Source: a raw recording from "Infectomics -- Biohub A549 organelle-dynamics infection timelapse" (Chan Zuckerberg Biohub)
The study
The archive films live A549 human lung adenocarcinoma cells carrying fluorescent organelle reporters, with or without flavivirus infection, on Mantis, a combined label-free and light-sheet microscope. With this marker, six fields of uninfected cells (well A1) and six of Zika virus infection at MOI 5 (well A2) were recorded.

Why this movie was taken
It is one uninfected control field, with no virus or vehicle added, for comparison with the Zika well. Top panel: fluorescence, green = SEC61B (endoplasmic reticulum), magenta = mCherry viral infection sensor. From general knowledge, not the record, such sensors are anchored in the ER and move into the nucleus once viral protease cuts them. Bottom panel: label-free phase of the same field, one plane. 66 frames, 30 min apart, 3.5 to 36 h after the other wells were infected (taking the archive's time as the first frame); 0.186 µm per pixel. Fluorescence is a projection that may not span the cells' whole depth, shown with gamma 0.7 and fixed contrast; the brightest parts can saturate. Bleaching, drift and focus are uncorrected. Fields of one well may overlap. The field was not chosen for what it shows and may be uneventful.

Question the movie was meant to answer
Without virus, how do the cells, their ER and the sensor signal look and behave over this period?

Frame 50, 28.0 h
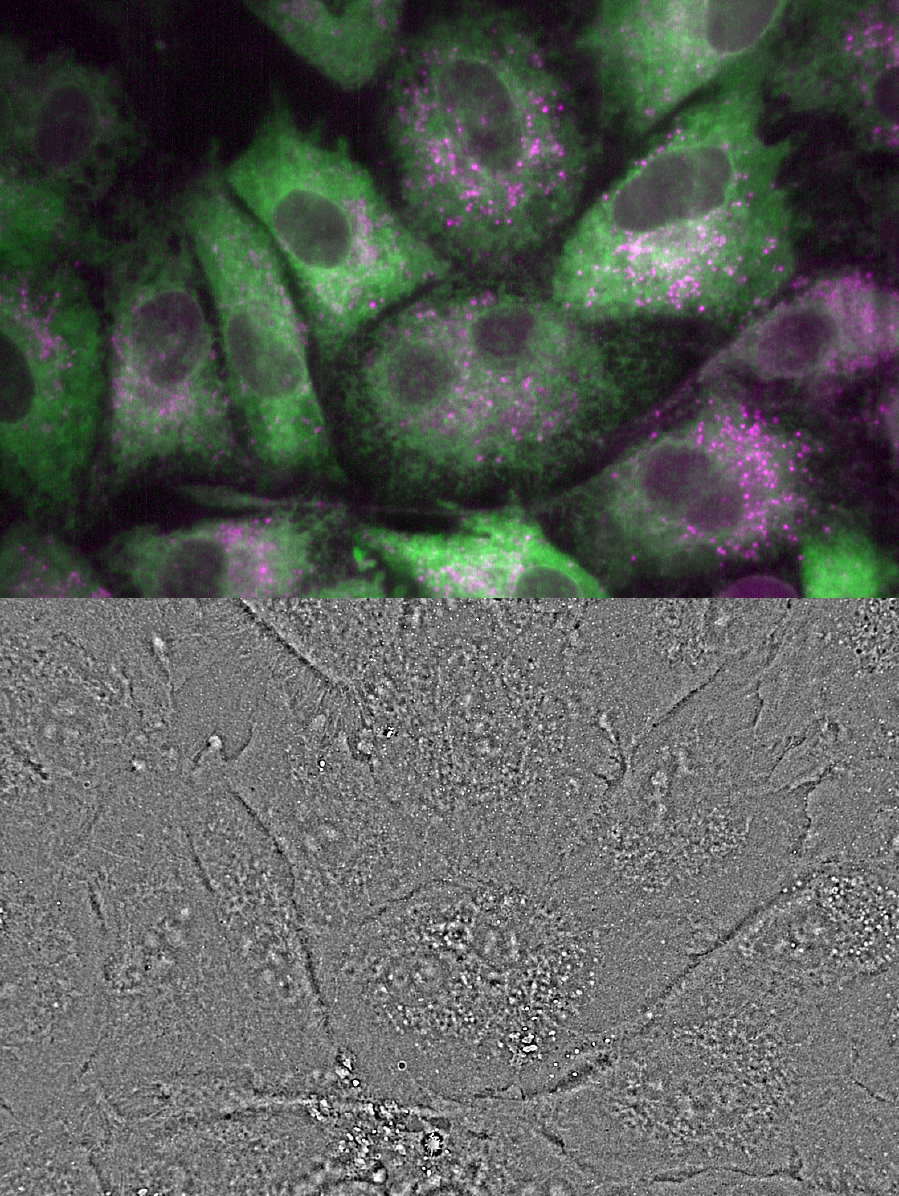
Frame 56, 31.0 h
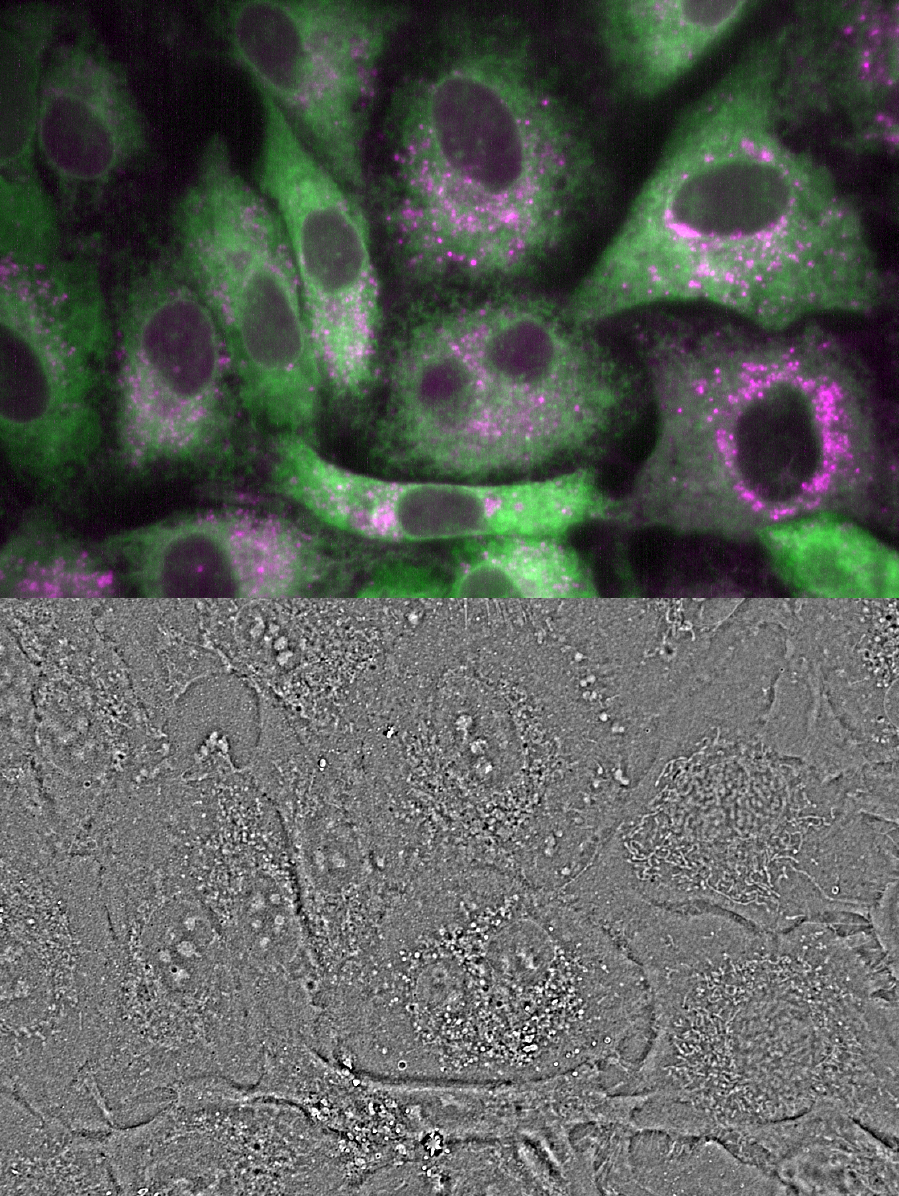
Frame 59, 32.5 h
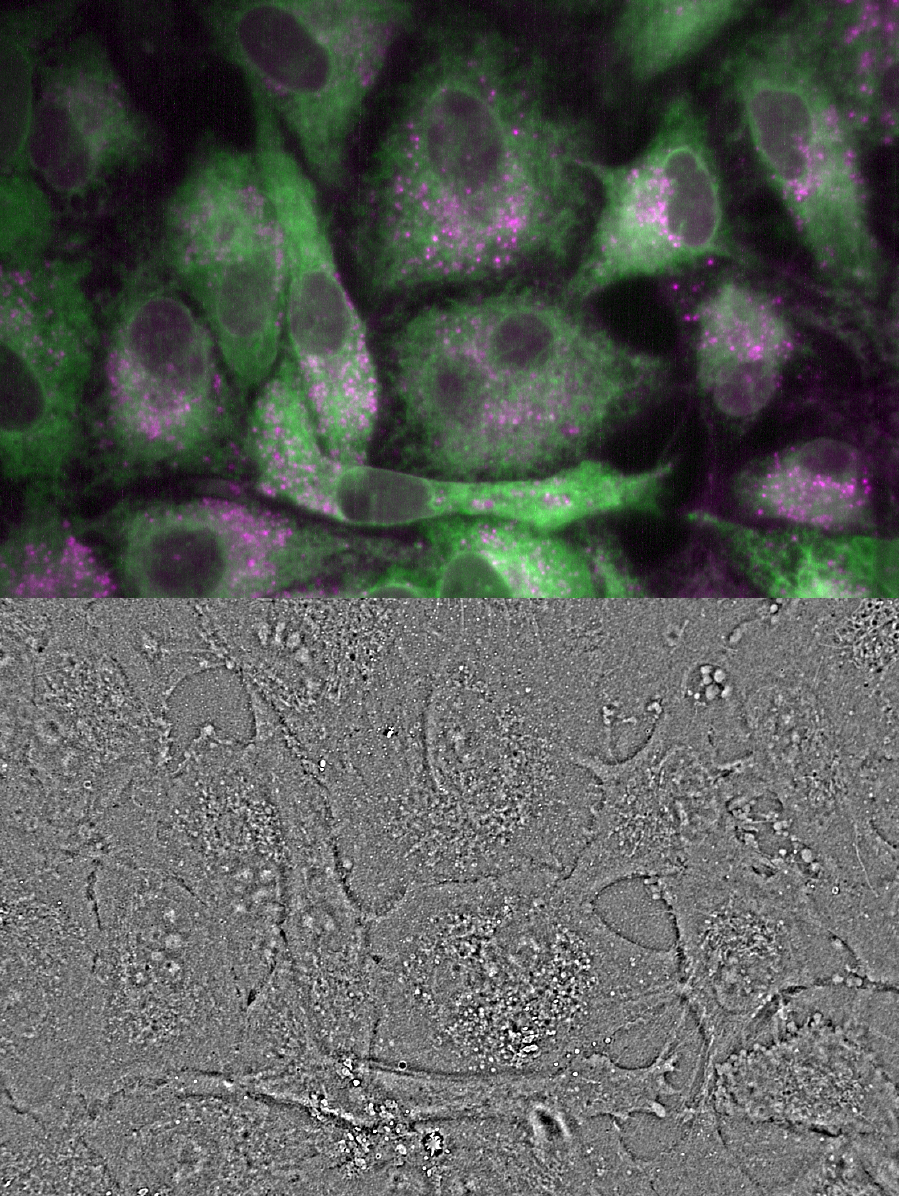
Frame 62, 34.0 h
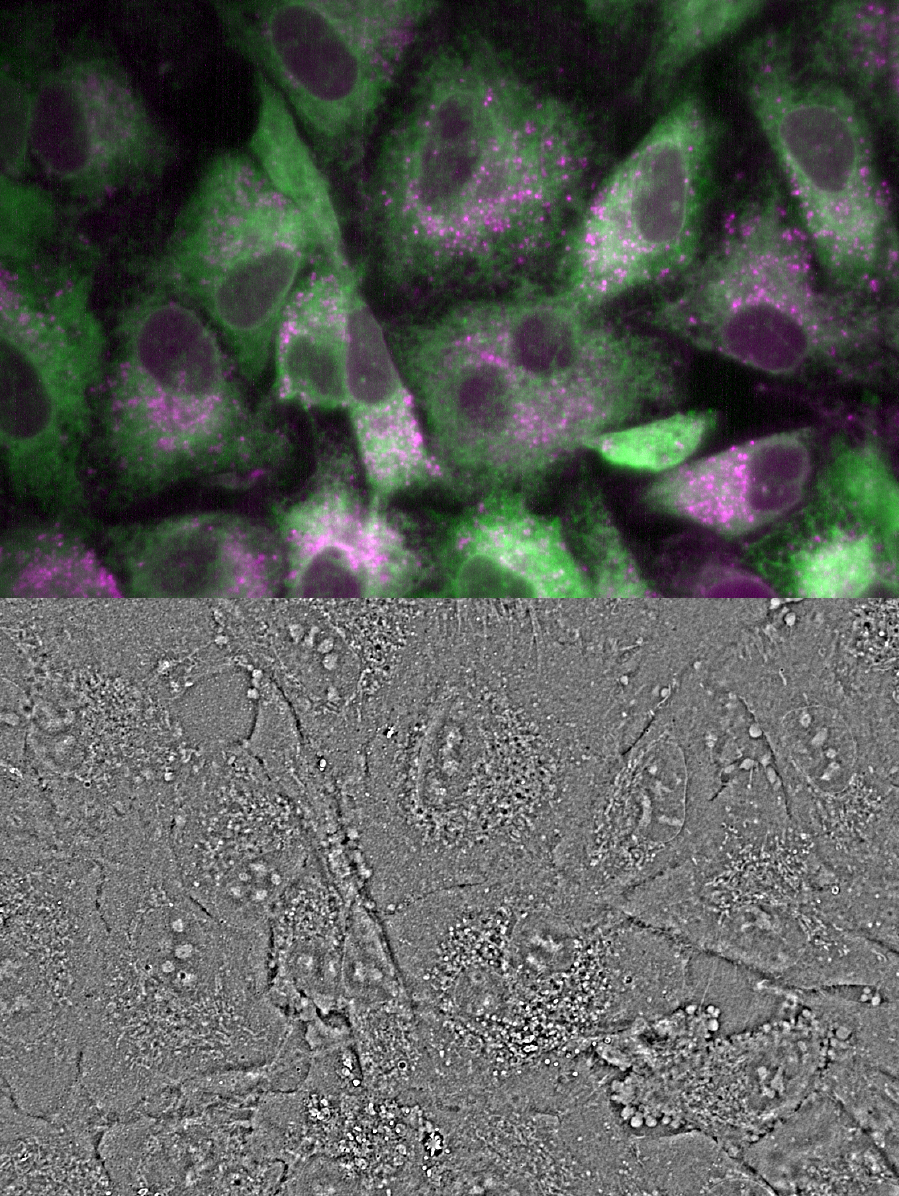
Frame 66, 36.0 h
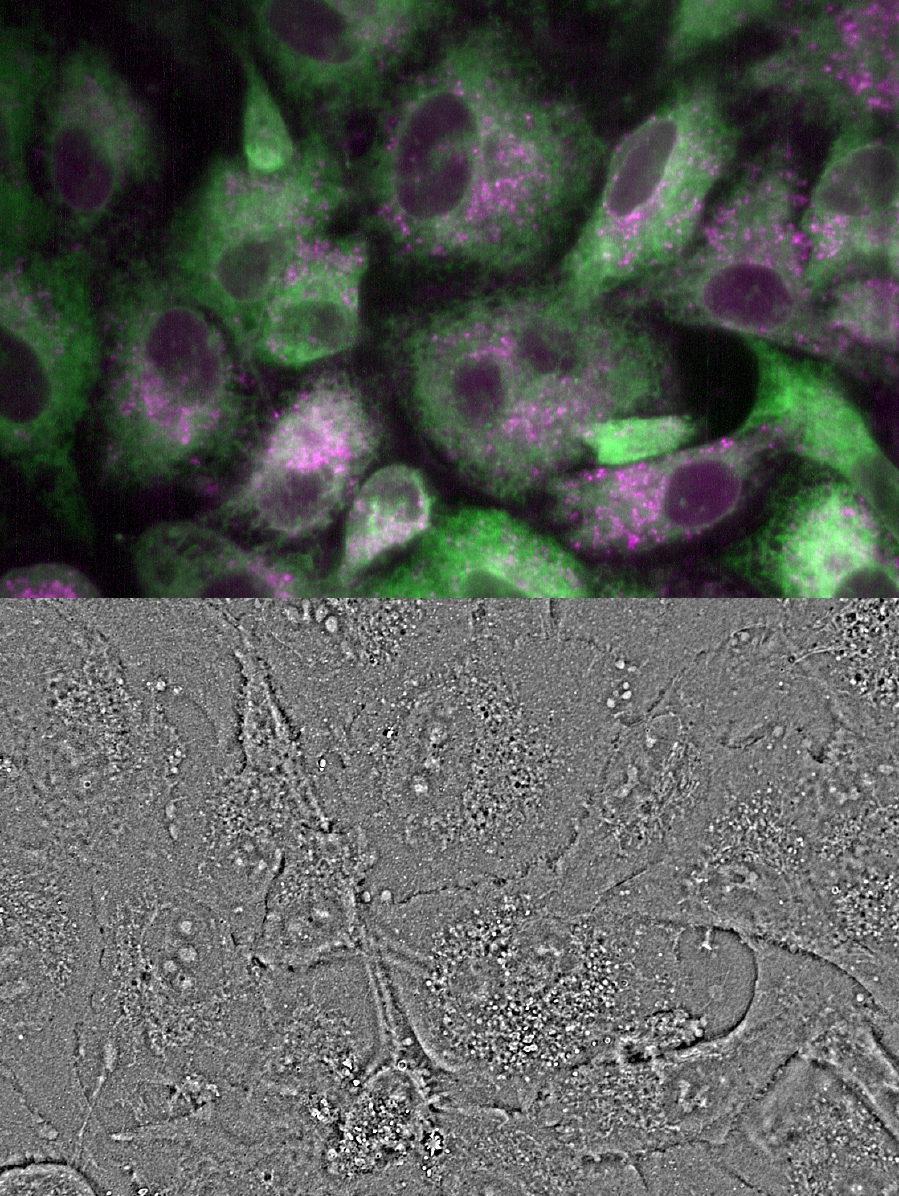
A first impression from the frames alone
Migrating cell apparently leaves an anucleate, ER-dense and puncta-poor fragment. Seen: the nucleus moves to the puncta-rich end while the opposite arm thins. By 34.0 h a bright SEC61B sliver with few puncta and no visible nucleus is isolated, and it persists to 36.0 h. Inference: the body contracted while the arm stayed adhered, tearing off cytoplasm. Organelles appear sorted unequally, with ER going to the fragment and most sensor puncta staying with the nucleus. The arm had grown toward the gap opened by two dividing neighbours, so the mitotic gap may have set up the tear.

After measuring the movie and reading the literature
Crawling cell tears off a nucleus-free piece
In one event, an uninfected lung cancer cell stretched out a long arm, pulled its nucleus the other way, and left the arm's end behind as an apparently separate piece without a visible nucleus for at least two and a half hours.

What could not be tested comes first: complete severing, absence of DNA, and the forces involved. There is no membrane, DNA, adhesion or myosin label, images are 30 min apart, and fluorescence is a projection.

In one event, in 1 of 6 movies, an uninfected A549 cell appears to have torn in two without dividing. From frame 53 it was a single bright bar with one nucleus beneath a binucleate cell. When the neighbour on its right rounded at frame 57, the arm's tip advanced into the cleared space. The nucleus and puncta-rich end then moved left and upward, the neck thinned, and between frames 60 and 61 the arm's end came away. It moved by about 9.6 µm, shrank from 184 to 103-135 µm², and was present in 6 of 6 frames to the end, at least 2.5 h.

No nucleus is visible. The parent's nucleus lowers smoothed SEC61B to 0.19 of the bright level (2 of 2 frames); the fragment stays at 0.51-0.66 (4 of 4 frames). The projection could hide a thin tether or an overlap, but could not by itself produce the ordered thinning, gap and recoil. In frame 61 the tail follows the binucleate cell, and in phase the border with the daughter cell is indistinct in frames 62-64.

Unequal sorting at the break is not supported. The distal arm was already poor in puncta (2.6-2.9 per 100 µm², against 19-24 at the nucleated end) and its red/green ratio, 0.42-0.43, is near the fragment's 0.37-0.53. Later fragment counts reach 10-12 in three of five frames, so "puncta-poor" weakens with time. SEC61B brightness rose as the area fell, which suggests thickening, but area times mean also fell, so constant content is not shown. Adhesion, contractility and the mitotic gap as causes are inferences from one event.

One of five other movies, a field of the same well, holds a similar body for about 20 h by eye, with its origin at or beyond the field's edge. Shedding was seen in 0 of 5. The search was coarse and the automatic screen missed that body, so no rate or virus effect can be given.

The record has no paper. Nearest in print, PMC4063953 describes the same sequence in infected endothelial cells: failed rear retraction, elongation, broken link, and a fragment that crawls for hours. BepC alone causes it in several cell types (PMC7842913; PMC7842960). What is left as new is one untreated A549 case with an ER label.

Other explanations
1. A thin tether remains under the binucleate cell. About 12%. For: the tail along that cell's edge in frame 61; no membrane label, and the projection could hide it. Against: a dark gap in boosted SEC61B contrast, then recoil.
2. A separate cell or a neighbour's lamella that overlapped the arm. About 5%. For: projection, and contact with the daughter cell in phase. Against: the arm is continuous with the nucleated bar from frame 53, and the fragment keeps the arm's red/green ratio, unlike the magenta-rich daughter.
3. A hidden nucleus or a dying cell. About 3%. For: blebs in phase. Against: no nucleus-sized dip, persistence to the last frame. Later death of the fragment is open.
4. Focus or splice artefact. Under 1%: neighbours stay sharp and continuous through frames 59-66.
A fringed, out-of-focus phase object lies near the bar's lower margin from about frame 54 and moves with the fragment in 61. It could be debris or a local attachment; its role in the tear is unknown.

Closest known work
Nearest: PMC4063953 (opened): HUVECs infected with Bartonella henselae lacking bepDEF elongate through failed rear retraction, the thin link breaks, and the fragment left behind migrates for a few hours and halts. Same sequence; differs in cell type, bacterial trigger and LifeAct label.
PMC7842913 (opened): BepC expression causes fragmentation in HeLa, HUVEC, HEK293T and MEFs, through GEF-H1/RhoA and an imbalance of stress fibres and adhesions. No mechanism was measured here.
PMC7842960 (opened): the same phenotype, fragments without signs of apoptosis or necrosis.
PMC13419584 (abstract only): motile neutrophil cytoplasts in lung capillaries.
PMC12341899 (abstract only): enucleated cells still migrate.
Left as new: one occurrence in an untreated A549 cell, seen with an ER label.

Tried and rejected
Template matching of field edges for overlap: no convincing match (best 0.80), and no known overlapping pair to calibrate it, so overlap is undecided. Puncta at a permissive threshold gave 18-28 peaks per fragment, not clearly above noise, and that count does not support "puncta-poor"; a stricter threshold was used. The small bright blob screen found the known fragment in 6 of 6 frames; its other control tracks were nucleated cells or rounded or vesicle-like bodies, and the Zika tracks were mostly ER masses beside sensor-filled nuclei; it missed the body in A_1_002000. Two automatic tracks of that body jumped to neighbours or merged with them. Their dips, 0.67 in frame 27 and 0.34-0.41 in frames 25-33, come from unreliable masks, so its lack of a nucleus rests on the eye alone.

